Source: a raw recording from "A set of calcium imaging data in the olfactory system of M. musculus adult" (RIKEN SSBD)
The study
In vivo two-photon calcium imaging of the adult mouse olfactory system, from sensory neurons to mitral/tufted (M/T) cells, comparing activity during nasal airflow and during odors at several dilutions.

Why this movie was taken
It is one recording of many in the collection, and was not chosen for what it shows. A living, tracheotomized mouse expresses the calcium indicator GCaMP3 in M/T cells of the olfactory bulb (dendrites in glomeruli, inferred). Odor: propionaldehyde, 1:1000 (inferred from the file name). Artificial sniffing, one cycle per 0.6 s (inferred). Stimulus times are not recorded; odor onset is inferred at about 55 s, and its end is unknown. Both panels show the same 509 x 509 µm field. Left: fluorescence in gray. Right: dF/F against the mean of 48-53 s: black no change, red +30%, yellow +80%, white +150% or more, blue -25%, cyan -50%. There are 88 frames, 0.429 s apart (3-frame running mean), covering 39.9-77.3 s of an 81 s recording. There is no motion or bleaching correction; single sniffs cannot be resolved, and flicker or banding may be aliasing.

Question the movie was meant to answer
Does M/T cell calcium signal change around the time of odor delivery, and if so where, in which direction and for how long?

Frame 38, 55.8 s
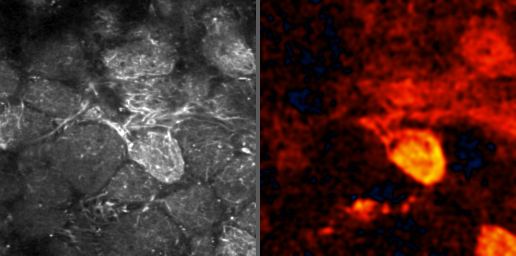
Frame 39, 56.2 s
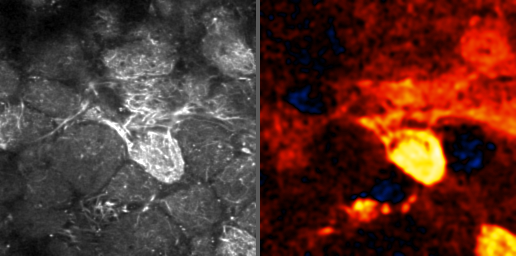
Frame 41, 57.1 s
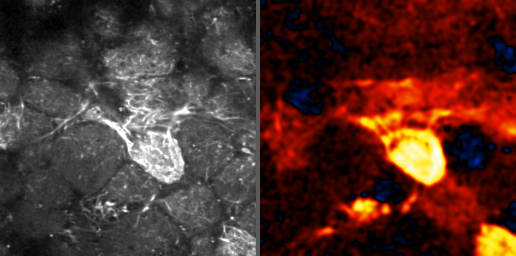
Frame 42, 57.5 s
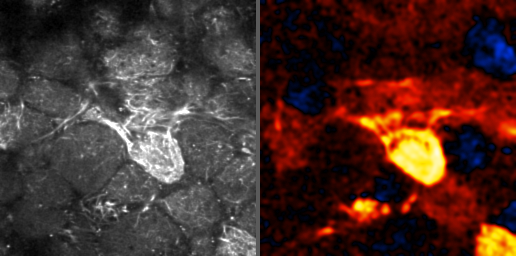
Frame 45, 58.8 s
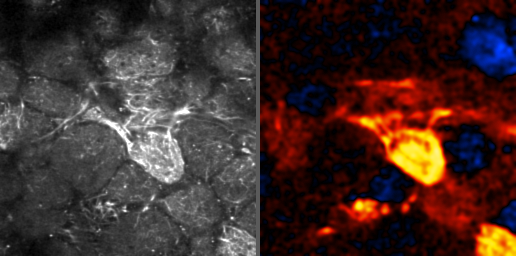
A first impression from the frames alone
A burst of about half a second turns into suppression that deepens for about ten seconds and recovers in two phases. Seen: tufts rise to about +35%, fall below reference by 57.5 s, deepen steadily to about -28% at 68.3 s, recover quickly to about -17% by 69.1 s, and then stay near -12% to the end. The ramp and the fast step at odor end suggest two parts, one tied to the stimulus and one that outlasts it. Known: M/T suppression can accompany reduced glutamate input. Inference: the odor may first excite and then block or desensitize airflow-driven sensory neurons, or onset excitation may recruit lasting inhibition. The depth varies between repeats.

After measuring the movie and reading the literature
Odor flash, then a weakened sniff-driven rhythm
In one input unit (glomerulus) of a mouse's olfactory bulb, an odor caused a short flash of activity and then, in three of three repeats, dimmed the unit and weakened the small sniff-by-sniff rhythm seen there before the odor, strongly in two repeats and mildly in one.

Mitral and tufted cells can be driven by air moving through the nose without added odor. What does a long odor do to one glomerulus that first flashes and then goes dim? Where and how the dimming arises could not be tested here: there is no presynaptic signal, no air-only trial and no airflow record.

The observation holds. The upper-right glomerulus rises for three displayed frames, falls below its reference by 57.5 s, is lowest at 68.3 s, recovers about a third within a second and stays dim to the end. The tissue moves by 0.3 pixel or less and keeps its texture. The running mean stretches the burst; undoing it leaves mainly one frame, about one sniff. Surrounding tissue supplies part of the burst and most of the final extra dip, but subtraction leaves the main shape.

All three trials of this glomerulus show burst, suppression and fast then slow recovery. The ten-second deepening is clear in two of three. I expected a decaying excitation over constant suppression to explain it, but in the main trial a true ramp fits better, so the ramp remains unexplained.

The apparent noise before odor has a peak at 0.66 Hz, where a 0.6 s sniff should appear when sampled every 0.43 s. In three of three trials this ripple is lower during odor than in every pre-odor window: to about a fifth in the two deeply suppressed trials and about two thirds in the weakly suppressed one. It partly returns in the two strong cases. Its second harmonic does not grow. The strongly excited glomerulus more than doubles its own ripple and a top-edge one largely keeps it, so airflow was running and the measure worked. The dimming here therefore probably includes loss of sniff-driven activity.

Some measurements go against a tidy rule. Regions of unchanged brightness also show somewhat less ripple, with medians of 0.67-0.82, partly from selecting high starting values. In trial 4, other suppressed areas keep most of theirs. The claim is limited to one glomerulus in one animal, with one odor.

Reduced sensory drive and bulbar inhibition are about equally likely. Others found suppressed mitral/tufted calcium nearly always matched by reduced glutamate. Inhibition set off by the burst fits less well, since the largest burst had the weakest suppression. The two recovery parts are a description, not evidence of two mechanisms.

The presumed source paper could not be opened. Excited-then-suppressed glomeruli are published; the weakening of the airflow rhythm was not found in the passages read. Fast imaging of sensory terminals and mitral/tufted dendrites here, with air-only switching, would decide.

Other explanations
1. Reduced sensory input (receptor inhibition, desensitization or block of airflow-responsive neurons). For: the sniff rhythm itself weakens; in PMC8059884 suppressed M/T calcium nearly always came with reduced glutamate. Against or missing: no presynaptic signal. About 45%.
2. Inhibition inside the bulb (lateral, or on sensory terminals or external tufted cells). For: active neighbours throughout; recovery begins as they switch off. Against: the strongest neighbour is alike in trials 5 and 6 (+59.5, +61.8%) while suppression here differs twofold (-29, -13%), and the left glomerulus changes the other way across trials (-0.6, -7.5, -13.5% in 4, 5, 6). About 40%.
3. Onset burst recruits lasting inhibition. Against: the largest burst has the weakest suppression (3 trials, a hint only). About 10%.
4. Airflow or valve change. Against: other glomeruli keep or raise their ripple. The moderate ripple drop in flat regions leaves a small change in flow possible, and a valve part of the onset burst, which is also in the ring, is not excluded. About 10% as a contribution.
5. Motion, focus, bleaching or hemodynamics as the whole cause. Against: stable texture, 0.3 px shift or less, partial reversal, sharp borders, loss of a sniff-frequency signal. Under 5%.
6. Two recovery phases as two mechanisms. The two-part shape is seen in 3 of 3 trials, but ring light deepens the trough, and indicator decay and drift may contribute; the active glomerulus also ends at -11 to -13%. Cannot tell.

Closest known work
Nearest, opened: PMC8059884, glutamate and calcium in M/T dendrites under repeated inhalation. Same: suppressive and excited-then-suppressed responses (biphasic in 26 of 748 glutamate pairs), and suppressed calcium nearly always accompanied by reduced glutamate. Left as new: one glomerulus whose air-driven rhythm weakens during odor suppression, not found in the passages read.
PMC11908152 (opened): suppressed M/T glomeruli in awake mice scale with excitation and concentration; no sniff ripple in passages read.
PMC7335155 (opened): antagonism in sensory neurons, with inhibitory responses easier to see in glomeruli; makes a peripheral origin plausible but concerns mixtures.
PMC7378796 (opened): sniff-locking of sensory and M/T cells visible with GCaMP; no odor suppression of it in passages read.
PMC6597857, PMC8578712 (abstracts only): inhalation-linked dynamics and glutamatergic drive.

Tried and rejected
- Drift, focus, saturation (about 0.1% of pixels), repeated frames: none found.
- Whole response as spill from neighbours: rejected; ring subtraction leaves burst, suppression and ripple loss (ratios 0.24, 0.73, 0.23).
- Running mean as cause: it cannot create suppression lasting 10 s. It does widen the burst and cut the sniff ripple to 19% of its size, so amplitudes rest on a fivefold correction; before/during ratios do not.
- Fixed-scale copy of the excited neighbour as the ramp: rejected; the fitted weight differs tenfold (0.14, 0.30, 0.03 in trials 5, 6, 4).
- My own overlap account of the ramp: lowered after a check.
- Steady deepening as a rule: ring-subtracted slopes -0.84, -2.07, -0.13%/s in trials 5, 6, 4.
- Stopped airflow: rejected.
- Another trial: not in the list.

